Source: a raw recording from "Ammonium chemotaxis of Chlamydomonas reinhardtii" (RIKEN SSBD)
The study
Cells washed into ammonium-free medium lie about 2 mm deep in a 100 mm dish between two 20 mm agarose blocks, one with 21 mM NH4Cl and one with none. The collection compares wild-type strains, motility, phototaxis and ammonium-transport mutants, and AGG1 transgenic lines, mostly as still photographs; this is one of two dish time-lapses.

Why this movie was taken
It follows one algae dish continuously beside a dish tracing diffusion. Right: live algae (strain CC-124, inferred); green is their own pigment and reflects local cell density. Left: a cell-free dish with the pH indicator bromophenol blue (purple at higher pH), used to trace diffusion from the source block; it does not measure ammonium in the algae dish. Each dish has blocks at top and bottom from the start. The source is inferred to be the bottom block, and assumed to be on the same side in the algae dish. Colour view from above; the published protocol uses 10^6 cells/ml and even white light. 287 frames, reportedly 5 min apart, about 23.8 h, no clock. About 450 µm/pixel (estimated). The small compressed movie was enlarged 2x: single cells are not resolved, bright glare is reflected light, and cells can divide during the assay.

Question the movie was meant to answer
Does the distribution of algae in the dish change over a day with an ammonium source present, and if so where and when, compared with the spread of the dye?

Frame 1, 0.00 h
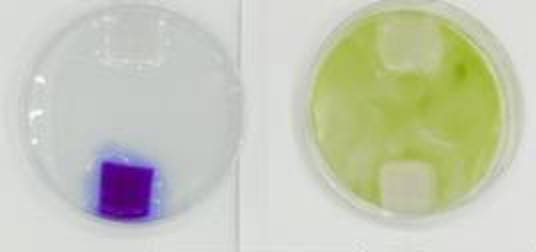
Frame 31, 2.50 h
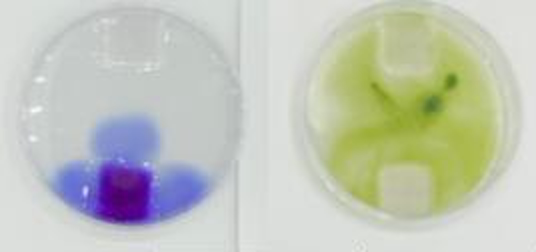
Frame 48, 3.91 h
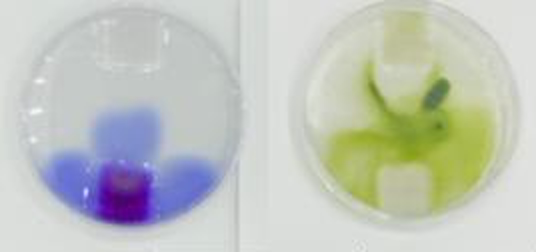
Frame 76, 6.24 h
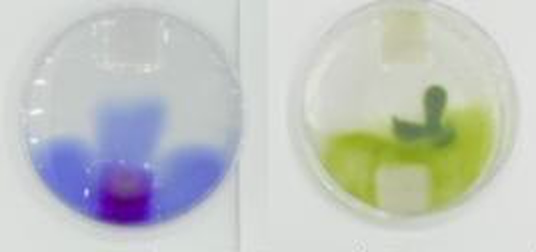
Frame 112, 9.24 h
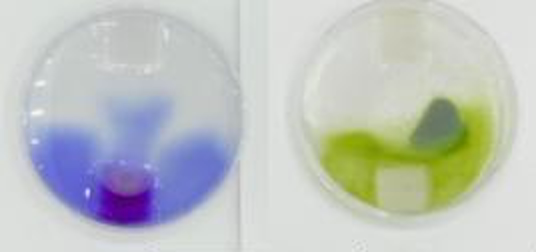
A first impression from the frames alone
Algae clear around the blank block in a rounded, lobed pattern that resembles a mirror image of the dye lobes. Seen: from about 2 h the two dense streaks start beside the blank block, slope inward and meet near mid-dish. They outline a pale rounded space about one block width deep, and further pale areas open on either side. In the dye dish a rounded central lobe of similar reach and two side lobes, separated by clefts, spread from the source block over the same hours. Inference: liquid leaving the blank block, for example because of a small density mismatch, may push cells away and collect them where outflows meet. The early clearing would then be partly hydrodynamic and not a response to ammonium. The notes treat the streaks as bioconvection or light effects and do not link their geometry to the block. The resemblance is approximate, and I have not measured it.

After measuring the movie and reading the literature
Algae clear walls before the blank block's flanks
In this one dish the algae leave a rounded pale space in front of the ammonium-free block that does resemble the dye's central lobe, but beside the block the dish empties from its outer wall inward, the opposite of the dye's side lobes; the cause was not tested.

What cannot be settled comes first: nothing here measures flow, the dye dish has no tracer in its blank block, and no dish is known to have had that block moved or removed. The idea that liquid leaving the blank block pushes cells away is therefore untested directly. Its predictions divide.

The front of the block partly favours it. Between about 1.7 and 5 h a rounded pale space opens there, framed by two streaks. Its clearing order matches the mirrored dye lobe, beyond distance from the block or from the streaks, in the red and green channels. The match nearly disappears in the yellow-green index, rests on one dish, and uses neighbouring pixels that are not independent. My earlier statement that distance explains it nearly as well was too strong.

The sides speak against it. Dye side lobes grow from the block's flanks. The algae instead clear at the wall by frames 26-29 and at the flanks only by 46-47, in a graded sequence that is the same on both sides and in four of four colour measures. Clearing beside the block follows distance from the wall (rho 0.90) and not the mirrored dye (-0.25), whereas the dye matches its own left-right flip well (0.79). Onset also differs: dye spreads from the start, while cells in front of the block begin to thin at about frame 19-22. The right streak is older than any clearing.

In the six-dish movie the wall clears before the block flank in 7 of 7 testable halves from 5 of 6 dishes; the sixth loses too few cells. Two of those 7 do not show a graded wall-inward sequence, and in 5 of 5 halves with data the block front clears last, unlike the main dish, where the flanks do. So wall-before-flank repeats, and the full order does not. In bottom-left the cells gather on the midline without lasting preference for either block, but its block contents are unmarked.

I infer aggregation away from the walls, perhaps with bioconvection, and a possible small local effect at the block front. The source paper already reports centre-first gathering in this assay, and wall-to-centre aggregation of this alga is known at a much smaller scale under dim light. Blocks and cells share the same medium, which makes a solute-driven outflow unlikely but does not exclude it. What is left as new is descriptive: the order in which regions empty, and a rounded sector before the blank block. Dishes with two blank blocks, no block, or beads would decide.

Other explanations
1. Outflow from the blank block as main cause: about 10%; as a minor local contribution to the front sector: about 25%. For: front-sector match. Against: no flank lobes, loss in front starts about 1.7 h in, and blocks and cells share TAP-N medium, so little solute mismatch is expected; brief cooling from 4 C storage should fade within minutes (inference). Untested: no tracer.
2. Ammonium chemotaxis alone: about 15%. For: cells end in the source half. Against: walls clear before flanks; S3 bottom-left shows no block preference, but its block contents are unknown.
3. Light or meniscus pattern at walls and block edges alone: about 12%. CC-124 is negatively phototactic; lighting is reported even. Cannot be tested here.
4. Imaging artefact: about 3%. The movie is small, compressed and enlarged 2x, without projection or averaging. Compression blurs colour, and the yellow-green index weakens the front match, so that match is the part most exposed. Wall-before-flank order survives 4 of 4 colour measures, drift correction, and a step at frames 22/23.

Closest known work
Nearest: PMC10319813 (opened), same assay and movie, reports centre-first collective gathering. Left as new: only the clearing order (wall before block flank) and the rounded front sector, both descriptive. PMC8633776 (opened in passages): C. reinhardtii above a critical density gathers in the centre of a 1.5 mm radius, 21 um deep chamber through self-generated oxygen gradients; same wall-to-centre form, but dim red light, sealed top, minutes; the mechanism may not carry over. PMC13014229 (opened in passages): lateral density differences of C. reinhardtii drive convection rolls; directed light, no blocks. PMC11621555 (opened in passages): ammonium lanes with 0 mM barriers; no comparable dish pattern in those passages.

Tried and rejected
Withdrawn from my first version: the dye outline on S3 source-side blocks as positive control. It beats chance, but an equal-area region chosen by distance from the block does better in 8 of 9 comparisons (IoU 0.37-0.54 against 0.25-0.44; reverse in 1, 0.23 against 0.28), so it shows nothing specific to dye shape. Replaced by the dye's left-right self-match. Withdrawn: 'distance from the block does nearly as well' in the front sector; partial correlations contradict it in red and green. Narrowed: flanks clear last only in the main dish. Drift, splice and channel as cause of the wall-before-flank order: rejected. Automatic S3 front tracking was unreliable and not used. Two literature searches on convection around agarose or density sources found nothing close.

